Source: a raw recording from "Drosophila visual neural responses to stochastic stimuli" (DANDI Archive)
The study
The authors image neurons of the motion-detection circuit in the optic lobe of living fruit flies viewing visual stimuli. They alter ion channel expression in single cell types to ask how the timing of excitatory and inhibitory inputs to the direction-selective T4 and T5 cells sets speed tuning.

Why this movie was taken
It is one of many recordings comparing manipulated and control flies, not chosen for what it shows, and may be uneventful. The female fly is labelled Tm3_GC6f_Mi1, read as a genetic control with the Mi1 driver and no channel manipulation; this reading rests on the label. Tm3 neurons, excitatory medulla inputs to T4, express GCaMP6f (brighter when calcium rises). Single grey fluorescence panel; no structures labelled. The clip is an excerpt, raw frames 9413-10192 of 11577, 4 averaged per frame: 195 frames, about 0.31 s apart, 0 to 59.69 s at the stated 13 Hz (the series header says 3 Hz, taken as an error). Stimulus identity and times are not stored. Frames appear already motion-corrected, so black margins and jumps can occur; bleaching is uncorrected. Horizontal stripes or uniform flicker are probably stray stimulus light. Smoothed by 1 px, fixed contrast, gamma 0.9, enlarged 2x; orientation and scale unknown.

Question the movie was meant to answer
Does Tm3 fluorescence change over the minute in this control fly, and if so where and with what timing?

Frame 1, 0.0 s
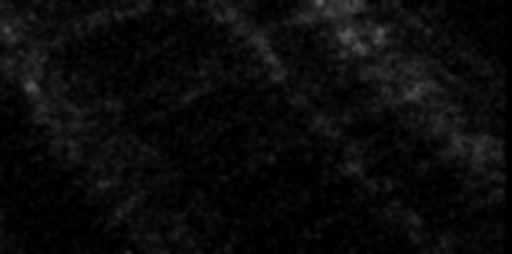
Tm3 neurons here appear to be at low calcium or only weakly active, since GCaMP6f is dim throughout their arbors, though a single frame cannot separate low calcium from sparse expression. Tm3 cells are columnar neurons, repeated across the medulla's map of visual space. Each has its cell body in the medulla cortex, branches in outer medulla layers, terminals in the inner layers where T4 dendrites lie, and an axon continuing to the lobula. From other work, the lamina neuron L1 releases glutamate that inhibits them; when light increases, L1 hyperpolarizes, Tm3 is released from inhibition, and calcium rises, with GABA receptors in the circuit also needed for the full response (PMC6845231). The terminals then release acetylcholine onto T4. T4 compares this fast excitation with differently timed inputs, including inhibition, to detect motion, so altering the kinetics of an input should shift its preferred speed. With the Mi1 driver but no channel manipulation, this fly should give the unaltered Tm3 response.

The arbors form roughly parallel bands: a broad, patchy, brighter one, a thinner one beside it, and a diffuse one farther away across a dark gap. These could be three medulla strata, or two strata and the lobula; this frame cannot tell. The patches within the broad band could be column-sized groups of neurites, or photon noise and uneven labelling. A response would appear as a rise from this level.

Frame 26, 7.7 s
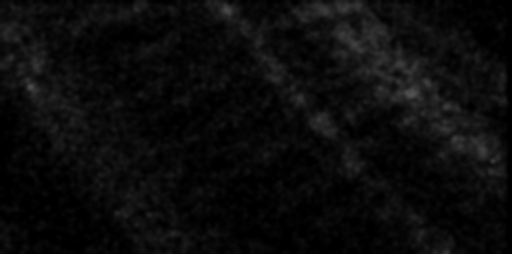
Tm3 calcium probably rises weakly and falls across the whole visible array, in two small humps. All bands brighten together from about 2.5 s to a first peak at 3.4 s, sag at 4.0 s, peak again near 4.9 to 5.2 s, and are back at the starting level by 6 s; the broad band gains less than twofold. A shorter flicker at 0.3 to 0.6 s is too brief to count as an episode. Thin parallel processes also appear across the dark gap. They pass from band to band in order and uncrossed, as columnar neurites do inside one neuropil, whereas axons to the lobula gather into bundles whose order inverts in the chiasm (PMC6797552). The far band is therefore more likely another medulla stratum than the lobula. Knots recur at the same places along the bands, so they are at least partly neurite clusters rather than noise.

Such a shared rise would fit light increments releasing many columns from L1 inhibition. Tm3 responses even to long flashes are transient (PMC6845231), so several seconds of elevation with a sag in the middle suggest repeated drive. The quick fall is compatible with GCaMP6f decay. Without stimulus times, one small episode cannot establish the cause.

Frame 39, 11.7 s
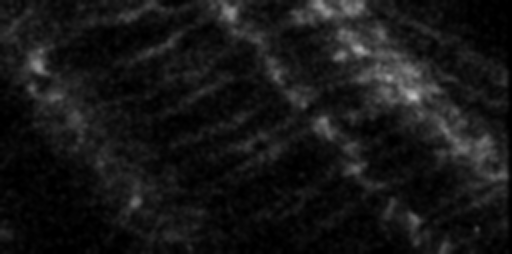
Tm3 neurons are brightening together again, so the rise is probably a second shared increase in calcium. All bands stay low to about 8.9 s, rise modestly by 10.2 to 10.5 s, sag through 11.4 s, then nearly double within one 0.3 s step at 11.7 s, most strongly in the broad band. A step this fast suits GCaMP6f, and the intervening sag suggests separate pulses of drive rather than one slow ramp. Luminance increments relieving many columns of L1 inhibition could produce this, though the stimulus is unknown.

The same neurite clusters brighten in place and no wave crosses the columns, at this time resolution. The columnar neurites become distinct as they too gain signal. Other faint processes appear on the outer side of the broad band and run obliquely along it. They are probably Tm3 axons turning into the chiasm toward the lobula, which would make the broad band the proximal medulla, layers M9 to M10, where Tm3 terminals contact T4; fibres leading to cell bodies remain possible.

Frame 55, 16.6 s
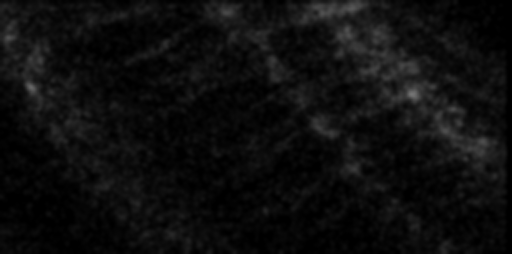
Tm3 calcium probably peaks and then falls in steps across the array. The broad band, probably the proximal output layer, holds its strongest signal from 12.0 to 12.9 s, drops by 13.5 s, rebounds at 13.8 s and is dim in all layers by 15.1 s. It recovers at 15.7 to 16.0 s and is low again at 16.6 s. Between 11.7 and 12.6 s these clusters brighten while the columnar neurites and the far band do not, which movement of the whole tissue would not easily explain. It favours a real calcium rise there, perhaps from columns released from L1 inhibition. The decline over two to three seconds is slower than GCaMP6f decay after a brief event, and the rebounds suggest that drive came in pulses.

The 15.7 s rebound begins from a moment of blur, so its first step is partly better focus. But it lasts two time points and raises total signal in every stratum, so a small calcium pulse is still the better explanation. By 16.6 s a knot in the far band has faded below its neighbour, while the clusters elsewhere stay in place.

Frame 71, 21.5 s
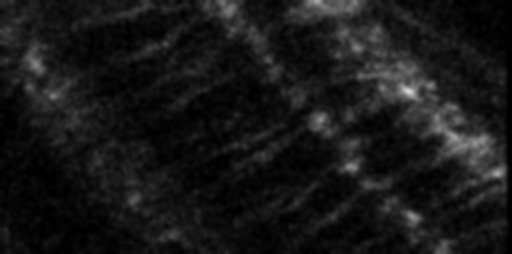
Tm3 neurons probably go through a quiet period and then a third shared calcium rise. All strata are dim from 16.6 to 20.6 s, lowest near 19.1 to 19.4 s, then brighten steeply from 20.9 s; by 21.5 s the broad band, thin band, columnar neurites and far band have each roughly doubled or more. The same clusters brighten in place, so known neurites are gaining signal. A rise within 0.9 s fits GCaMP6f after columns are released together from L1 inhibition, which would increase acetylcholine release onto T4.

The steep rises begin roughly 9 s apart, which hints at a repeating stimulus, though three events without stimulus times cannot establish that.

Unlike at 12.6 s, the columnar neurites rise strongly too, as expected if calcium enters the whole cell when it depolarizes. They look sharper mainly because they now stand out from the noise: the clusters keep their positions and the fine detail in the quiet and active states is equally crisp. Movement into focus therefore probably contributes little.

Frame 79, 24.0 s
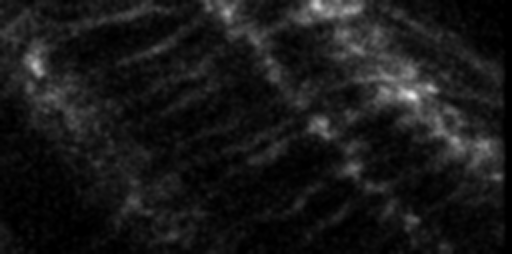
Tm3 calcium probably crests and then begins to fall: the broad band climbs to its strongest at 22.5 s, stays high with a small dip through 23.1 s, and by 24.0 s is back near its 21.5 s level. The thin band gains in the same proportion, about 1.7-fold at its upper end, though it is dimmer in absolute terms. The rise continues for about a second beyond the first step, and the plateau is longer than a single brief event would usually give with GCaMP6f, so the columns probably received sustained or repeated excitation before it waned.

As the broad band dims, several columnar neurites and the brightest knot in the far band remain distinct. A uniform loss of focus would not spare them, which favours a real calcium decline. The broad band's fine texture does soften slightly at 24.0 s, but softening spreads light within the band rather than removing it, so it explains little of the loss.

The peaks, near 12.6 and 22.5 s, follow their steep rises by different delays, which fits pulses of varying strength within each episode.

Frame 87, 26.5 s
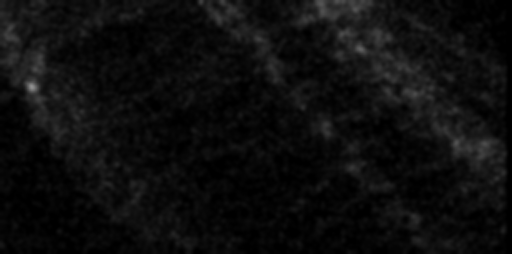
Tm3 calcium probably returns to a low level across the array, ending the third episode, after one last brightening. The broad band jumps by about a third at 24.3 s, falls back by 24.6 to 24.9 s, then fades through 25.5 s and is dim by 26.5 s. The thin band, columnar neurites and far band dim with it. This roughly two-second fall is slower than GCaMP6f usually decays after a brief event, so excitation probably tapered off, perhaps as L1 inhibition returned across many columns. Acetylcholine release onto T4 would then fall too. The whole episode has lasted over five seconds, much longer than the transient Tm3 response to one light step (PMC6845231), so repeated increments are a more likely drive than a single one.

Detail sharpens a little at 24.3 s, but total signal rises in every stratum as well, so a brief extra pulse is probable.

By 26.5 s the columnar neurites have almost sunk into the noise, and in the far band a neighbouring knot outlasts the formerly brightest one. The medulla clusters keep their places, so this looks like one neurite with a different time course, or a small local shift, rather than a new focal plane.

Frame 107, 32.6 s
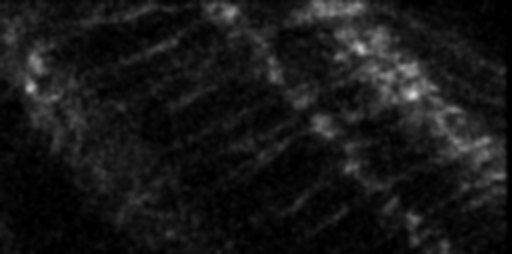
Tm3 neurons probably stay at low calcium for about four seconds and then begin a fourth shared rise, which builds in stages. All strata are dim from 26.5 to 30.5 s, lowest near 28.6 s. The broad band makes a small transient rise at 30.8 s, falls back by 31.4 s, then climbs through 31.7 s and reaches nearly three times its low level by 32.6 s. The clusters gain in place, and the thin band, columnar neurites and far band rise two- to threefold as well. This fits many columns being depolarized together, perhaps by release from L1 inhibition, with GCaMP6f following within about a second of each increment. Such a rise would increase acetylcholine release onto T4.

Episodes now begin near 2.5, 11, 21 and 31 s, so slow recurrence looks more plausible.

The staged climb resembles the paired steps at 10.2 and 11.7 s and suggests that drive arrives as several pulses. Fine neurites stand out at 32.6 s partly because detail is a little sharper there, but that could not treble the total signal of a whole stratum.

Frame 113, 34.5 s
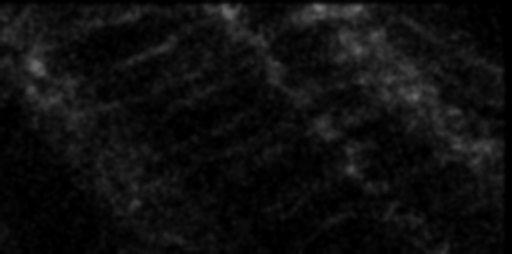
Tm3 calcium probably falls across the array soon after this peak, so the strongest phase lasts less than a second, shorter than the third episode's plateau. The broad band is brightest at 32.6 s, fades through 33.2 s with a slight recovery at 33.5 s, and is dim by 34.5 s, though still above its lowest level at 28.6 s. The same clusters dim in place, which fits many columns losing excitation together, perhaps as L1 inhibition returns. A decline over about two seconds again outlasts GCaMP6f decay after a brief event, so drive probably tapered off. Acetylcholine release onto T4 would wane with it.

The fall is uneven: one end of the thin band loses most of its signal by 33.8 s while the other end stays distinct, and the knot in the far band that was brightest at 32.6 s yields to its neighbour. Columns viewing different parts of visual space may be losing drive at different times, or a small local shift may contribute. At 33.2 s, when the signal has already fallen by a third, fine neurites are as sharp as at the peak, so the main decline is probably real.

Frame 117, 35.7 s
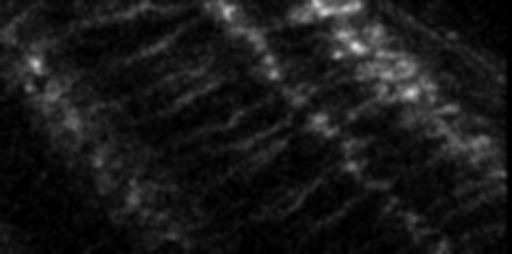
Tm3 calcium probably surges again about three seconds after the 32.6 s peak, as a second pulse within the fourth episode. The broad band recovers slightly by 34.8 s, sags at 35.4 s, then doubles within 0.3 s. The thin band, columnar neurites and far band all roughly double with it.

GCaMP6f can rise this fast if many columns depolarize together, and a gain shared by every stratum fits renewed release from L1 inhibition, which would send a burst of acetylcholine onto T4. Fine neurites also sharpen at 35.7 s, with separate columnar neurites and a longer row of far-band knots resolved. A return to focus may add to that crispness, but blur spreads light within a band rather than removing it, and the clusters stay in the same places. A doubling of whole-stratum signal is therefore explained more simply by calcium.

This early return does not break the recurrence of about 10 s between episodes. Like the two humps of the first episode, it suggests that one episode can contain several pulses.

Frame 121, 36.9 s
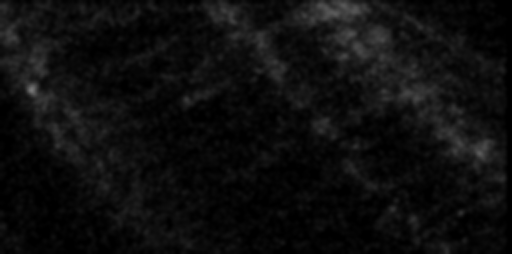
Tm3 calcium probably reaches a short, sharp peak and then collapses across the array in under a second. The broad band gains almost half again at 36.0 s, to nearly four times its quiet level, then loses about half its excess by 36.3 s and half of the remainder by 36.6 s, and is close to baseline at 36.9 s. The thin band, columnar neurites and far band follow the same course. Halving every 0.3 s or so is about as fast as GCaMP6f decay allows. It fits many columns losing excitation abruptly and together, perhaps as L1 inhibition returns, with acetylcholine release onto T4 ending quickly. This is closer to the transient Tm3 response seen after one light increment in other work (PMC6845231) than the long plateau of the third episode.

Fine neurites are still crisp at 36.6 s, when most of the signal has gone, so the fall is not lost focus. Texture softens only at 36.9 s, near the bottom. One far-band knot then outlasts its brighter neighbour, as at 26.5 s, so that neurite probably does not share the others' time course.

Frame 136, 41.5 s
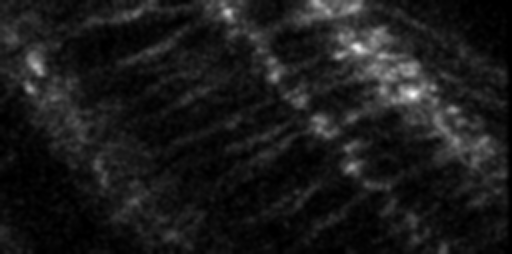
Tm3 neurons probably stay at low calcium for about four seconds, then begin a fifth shared rise. All strata remain dim from 36.9 to 40.9 s, with only flicker-sized changes, then brighten from 41.2 s; by 41.5 s the broad band has about trebled, and the thin band, columnar neurites and far band have risen by nearly as much in proportion. Many columns depolarizing together, perhaps released from L1 inhibition, would give GCaMP6f this sub-second rise and increase acetylcholine release onto T4.

Episodes beginning near 2.5, 11, 21, 31 and now 41 s support recurrence about every 10 s, and the 35.7 s return belongs within the fourth episode.

In the far band, the knot that persisted through the dim phase is again outshone by its neighbour, chiefly because the neighbour gains signal with the other neurites. Elsewhere the same clusters brighten in place and neurites are as sharp during much of the dim phase as now. A shift in focus would not raise every stratum in step, so calcium is the likely cause.

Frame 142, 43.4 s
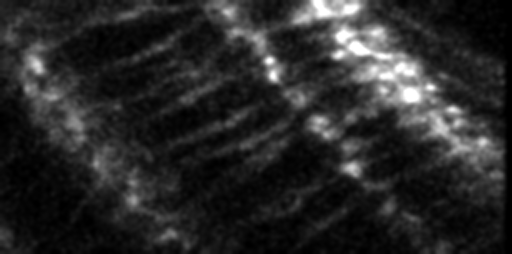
Tm3 neurons probably undergo a second, larger calcium rise after the first one ebbs. The broad band climbs a further quarter to a first peak at 42.2 s, fades to a low at 43.1 s, then doubles within 0.3 s to the highest level so far. The same clusters brighten in place, and the thin band, columnar neurites and far band rise too. GCaMP6f is fast enough to report many columns depolarizing together, perhaps on renewed release from L1 inhibition, and acetylcholine release onto T4 should surge.

Calcium is well supported here, because fine neurites in the broad band are already sharp at 43.1 s, before the jump. The gain is uneven: in the thin band, knots at one end double while those farther along rise by only about a third. Those columns may have received less drive, as would happen if the stimulus differed across visual space.

The 42.2 s peak now looks like a smaller first pulse, so several episodes may contain paired or repeated excitation.

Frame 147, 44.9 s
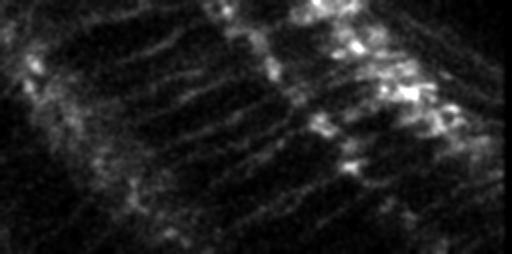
Tm3 neurons probably hold high calcium for about a second and then begin to lose it. The broad band stays near its peak from 43.4 to 44.3 s, then fades through 44.6 and 44.9 s but remains well above the quiet level. Fine neurites, including a small ring-like cluster, and many columnar neurites are at least as crisp at 44.9 s as at the peak, so lost focus cannot explain this fall. It fits waning excitation, perhaps as L1 inhibition returns, with GCaMP6f following and acetylcholine release onto T4 declining.

The fall is uneven along the columns. Clusters at one end of the broad band peak at 43.7 s and dim first, while those farther along, with the ring, strengthen until about 44.3 s. The thin band shows a similar bias. Columns viewing different parts of visual space could be driven at slightly different times, as a moving or patterned stimulus would do; a slight tilt could also produce this, although the clusters do not change position.

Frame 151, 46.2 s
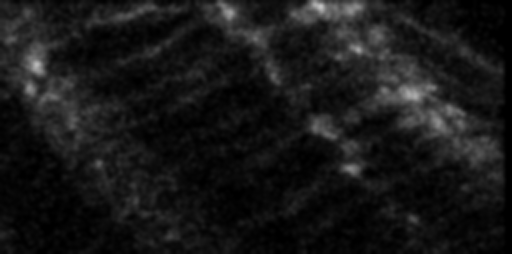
Tm3 calcium probably keeps falling through the second pulse of the fifth episode, gradually until 45.8 s and then faster: the broad band loses about a tenth at each step to 45.5 s, and more than a quarter at 46.2 s. Fine neurites are well resolved at 44.9, 45.5 and 45.8 s while the bands fade in place, so the decline is real, perhaps as L1 inhibition returns and acetylcholine release onto T4 wanes. A fall this slow outlasts GCaMP6f decay, suggesting that drive tapers off before it ends. Clusters and columnar neurites soften briefly at 45.2 s, but the total signal does not dip and recover, so this is only momentary blur.

Slight blur also accompanies the step at 46.2 s, but it would not remove signal from whole strata, and the thin and far bands fall with the broad one.

The ring and brightest cluster outlast neurites nearer the end that dimmed first, extending that bias. Columnar neurites behave in the opposite way, staying distinct toward that same end and nearly vanishing farther along by 46.2 s. Column-by-column timing is therefore unproven, and a slight tilt may contribute.

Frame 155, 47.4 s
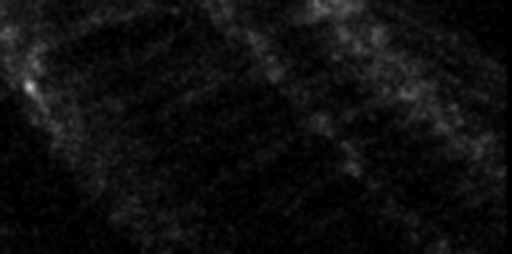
Tm3 calcium probably returns close to its quiet level, ending the fifth episode. The broad band loses more than half its remaining excess between 46.2 and 46.5 s, keeps fading through 46.8 and 47.1 s, and is low by 47.4 s, with the thin band and columnar neurites following. At 46.5 s fine neurites and many slender columnar neurites are well resolved although the bands are dimmer, so this loss is calcium rather than focus. The steepest loss, over about half a second, is within reach of GCaMP6f decay and fits excitation ending across many columns, perhaps as L1 inhibition returns, so acetylcholine release onto T4 should subside. From its first rise at 41.2 s, the episode has lasted a little over five seconds.

Neurites soften slightly at 46.8 and 47.1 s, and most columnar neurites sink into the noise by 47.4 s. In the far band, one knot fades while its neighbour stays bright and even strengthens against the general decline, as at earlier endings. That knot probably does not share the Tm3 response around it, or a small local shift favours it.

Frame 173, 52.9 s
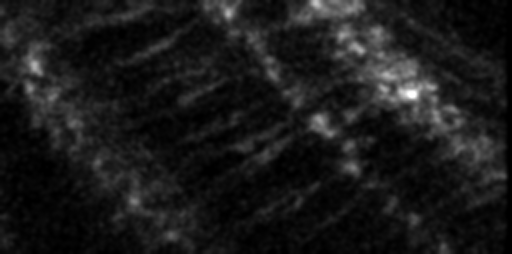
Tm3 neurons probably stay at low calcium for almost four seconds, then begin a sixth shared rise in two steps. All the responding strata remain dim and nearly flat from 47.4 to 51.1 s. A first pulse raises the broad band by about half at 51.4 and 51.7 s, with the thin band about doubling, and is gone by 52.0 s. A larger rise then starts at 52.3 s and brings the broad band to more than twice its quiet level by 52.9 s, with the other strata rising too. GCaMP6f would follow this fast if many columns were released from L1 inhibition together, and acetylcholine release onto T4 should increase. Episodes beginning near 2.5, 11, 21, 31, 41 and now 51 s strengthen the roughly 10 s recurrence, which suggests a repeating stimulus. A small pulse leading a larger one also recalls the starts of the second, fourth and fifth episodes.

The far-band knot that persisted through the quiet phase is outshone by its neighbour at 52.9 s, chiefly because the neighbour rises with the other neurites. The ring-like cluster and columnar neurites stand out at the same time. Clusters reappear in exactly the places they held before, so the two states sample essentially the same neurites.

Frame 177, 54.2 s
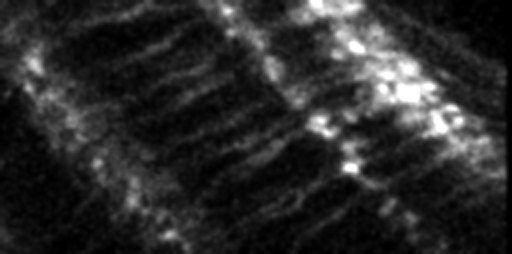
Tm3 calcium probably keeps climbing in the sixth episode, reaching one of the highest levels in the broad band by 54.2 s. It rises at every step, by roughly half from 52.9 to 53.5 s and by nearly half again to 54.2 s, with no ebb during the climb. A climb lasting over a second is slower than GCaMP6f needs for one brief event, which suggests that excitation builds or repeats, perhaps as columns stay released from L1 inhibition. Acetylcholine release onto T4 should then be strong.

Neurites are about equally sharp throughout, so focus adds little. From 53.8 to 54.2 s, broad-band clusters and part of the thin band brighten further while the columnar neurites and far band hardly change, which favours real calcium entry in those layers. If the broad band is the M9 to M10 output layer, this late gain is in the terminals that contact T4. Clipping at the brightest cluster hides its true peak. The ring-like cluster rises after that cluster, so its columns may be driven slightly later.

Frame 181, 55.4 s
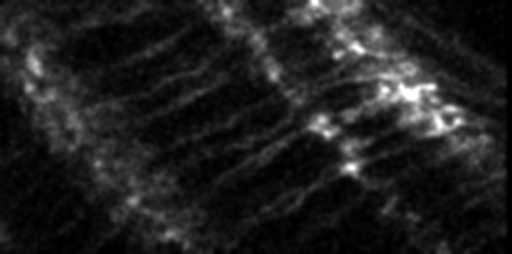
Tm3 calcium probably stops climbing and falls in the sixth episode. The broad band stays at its peak through 54.5 s, eases slightly by 54.8 s, then dims faster to 55.4 s while remaining well above the quiet level. Fine neurites and slender columnar neurites are at their sharpest of the episode at 55.4 s, so blur cannot explain this loss. It fits waning excitation as L1 inhibition perhaps returns across many columns, with acetylcholine release onto T4 declining.

The diffuse signal between neurites falls strongly, leaving the brightest cluster and ring standing out; clipping hides how much that cluster loses. Both ends of the broad band fall further than its middle, and the end that held on longer in the fifth episode now loses most, about two thirds of its excess. The order in which columns lose signal therefore is not fixed. Columns may be driven differently in each episode, as a changing stimulus would do, or a slight local shift may contribute; a tilt repeated in the same direction would not give this.

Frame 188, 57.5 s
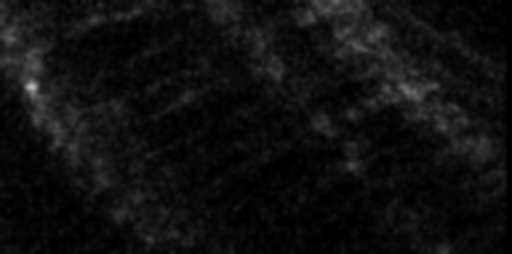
Tm3 calcium probably surges once more and then collapses, ending the sixth episode. The broad band dims slightly at 55.7 s and rebrightens by about a quarter at 56.0 s, including the diffuse signal between neurites, while fine neurites and the ring-like cluster look softer. Better focus would not explain that gain, and the thin band, columnar neurites and far band rise with it, so columns may have received another brief pulse. The broad band then fades steeply by 56.6 s and is dim by 57.2 to 57.5 s. GCaMP6f could follow such a fall if excitation ended across many columns, perhaps as L1 inhibition returned, and acetylcholine release onto T4 should subside.

The six episodes last roughly 4 to 6 s, about half of each cycle, which would suit a stimulus alternating with a rest period.

One far-band knot again brightens by 56.9 s as its neighbour and the columnar neurites fade. The clusters elsewhere keep their positions, so this is better read as a neurite with a different time course, or a small local shift, than as the cause of the general fall.

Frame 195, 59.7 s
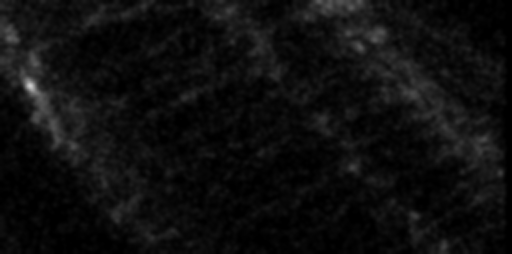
Tm3 neurons probably finish returning to low calcium and stay there. The broad band loses its small remaining signal between 57.5 and 58.2 s, then changes only slightly through 59.7 s, with the thin band also dim. Detail is as sharp at 57.8 and 58.2 s as in brighter moments, so this last loss is probably real. Columns perhaps stay under L1 inhibition, with little acetylcholine release onto T4.

One element of the far band does the opposite: from 58.5 s the persistent knot brightens and extends into a streak along its band, while the diffuse arbors around it stay low. It may be a neurite with calcium rising as the others fall, possibly of another cell, or a local shift may bring it into the plane. Its signal was modest in the early quiet periods and has been high in the last two, so it is not simply following the 10 s cycle.

Across the minute, Tm3 fluorescence rises six times, about 10 s apart, in every visible stratum and in the columnar neurites between them. The quiet level is almost the same at the end as at the start, so bleaching is slight. The pattern suits repeated shared excitation, though missing stimulus times leave its cause unproven.

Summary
Tm3 neurons are columnar cells that relay light increments to T4. From other work, L1 inhibits them with glutamate; brightening lifts this inhibition, with GABA receptors also contributing (PMC6845231), Tm3 calcium rises, and acetylcholine release excites T4. Here GCaMP6f rose together in all visible strata in six episodes, beginning near 2.5, 11, 21, 31, 41 and 51 s, with quiet periods between. Each lasted about 4 to 6 s. Most contained more than one pulse: the fourth peaked at 32.6 and 36.0 s, the fifth at 42.2 and 43.4 to 44.3 s, and the sixth had a small pulse at 51.4 s, a peak near 54.5 s and a further brightening at 56.0 s. The same clusters brightened in place, which fits many columns being excited together, probably by a repeating stimulus. Two other control flies of this study also rise about every 10 s. The arbors ended dim at 59.7 s, near their starting level, so bleaching was slight. The clusters kept their positions and fine detail was as crisp in quiet as in active periods, so focus explains little of the rises. Release onto T4 was not measured.

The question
Largely answered for this fly, though not for its cause. Tm3 fluorescence clearly changes. Peak signal in the broad band reached about 1.7, 3.0, 4.2, 3.8, 6.0 and 6.3 times the quiet level in successive episodes; these ratios depend on the display offset, and clipping understates the last two. The thin band, columnar neurites and diffuse far band rose together with it, by broadly similar factors in the larger episodes (five- to ninefold in the sixth). The broad band is probably the proximal output layer, M9 to M10, and the other two more distal medulla strata: the columnar neurites join them uncrossed, fine fibres continue beyond the far band, and an oblique bundle, probably axons bound for the lobula, runs outside the broad one. No label confirms this. The steepest steps take 0.3 s and falls take about 0.6 to 3 s. Compare 0.0, 36.9, 47.4 and 59.7 s (low) with 22.5, 43.4 and 54.5 s (high). Real calcium change is best supported at 12.6, 36.6, 46.5, 54.2, 55.4 and 56.0 s, when focus explains the change poorly. Latency to the stimulus and cause cannot be given without stimulus times, and one control fly says nothing about the manipulation.

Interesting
1. One knot in the far band does not follow the others. It stays bright or brightens as its neighbour fades (26.5, 47.4, 56.9, 59.7 s) and is much brighter in quiet periods after 47 s than before. It may belong to another cell, respond in antiphase, or shift locally into the plane. I am confident of the exchange, not its cause. A calcium-insensitive red marker with volume imaging would separate these.

2. Responses grow over the minute, from less than twofold to about sixfold, although the quiet level does not. The stimulus may differ between episodes, or the fly's behavioural state may change the gain; a slow drift of the plane is less likely because the same clusters stay in view. I am confident of the growth, not its cause. Repeating identical flashes while filming the fly would test it.

3. Columns do not all change together in detail. Near 43.4 to 44.9 s one end of the broad band peaked about 0.6 s before the other; near 55.4 s both ends fell before the middle. Columns viewing different places may be driven at different times, or the tissue may shift slightly. Low confidence. Full-field flashes and local spots, imaged faster with logged times, would distinguish them.

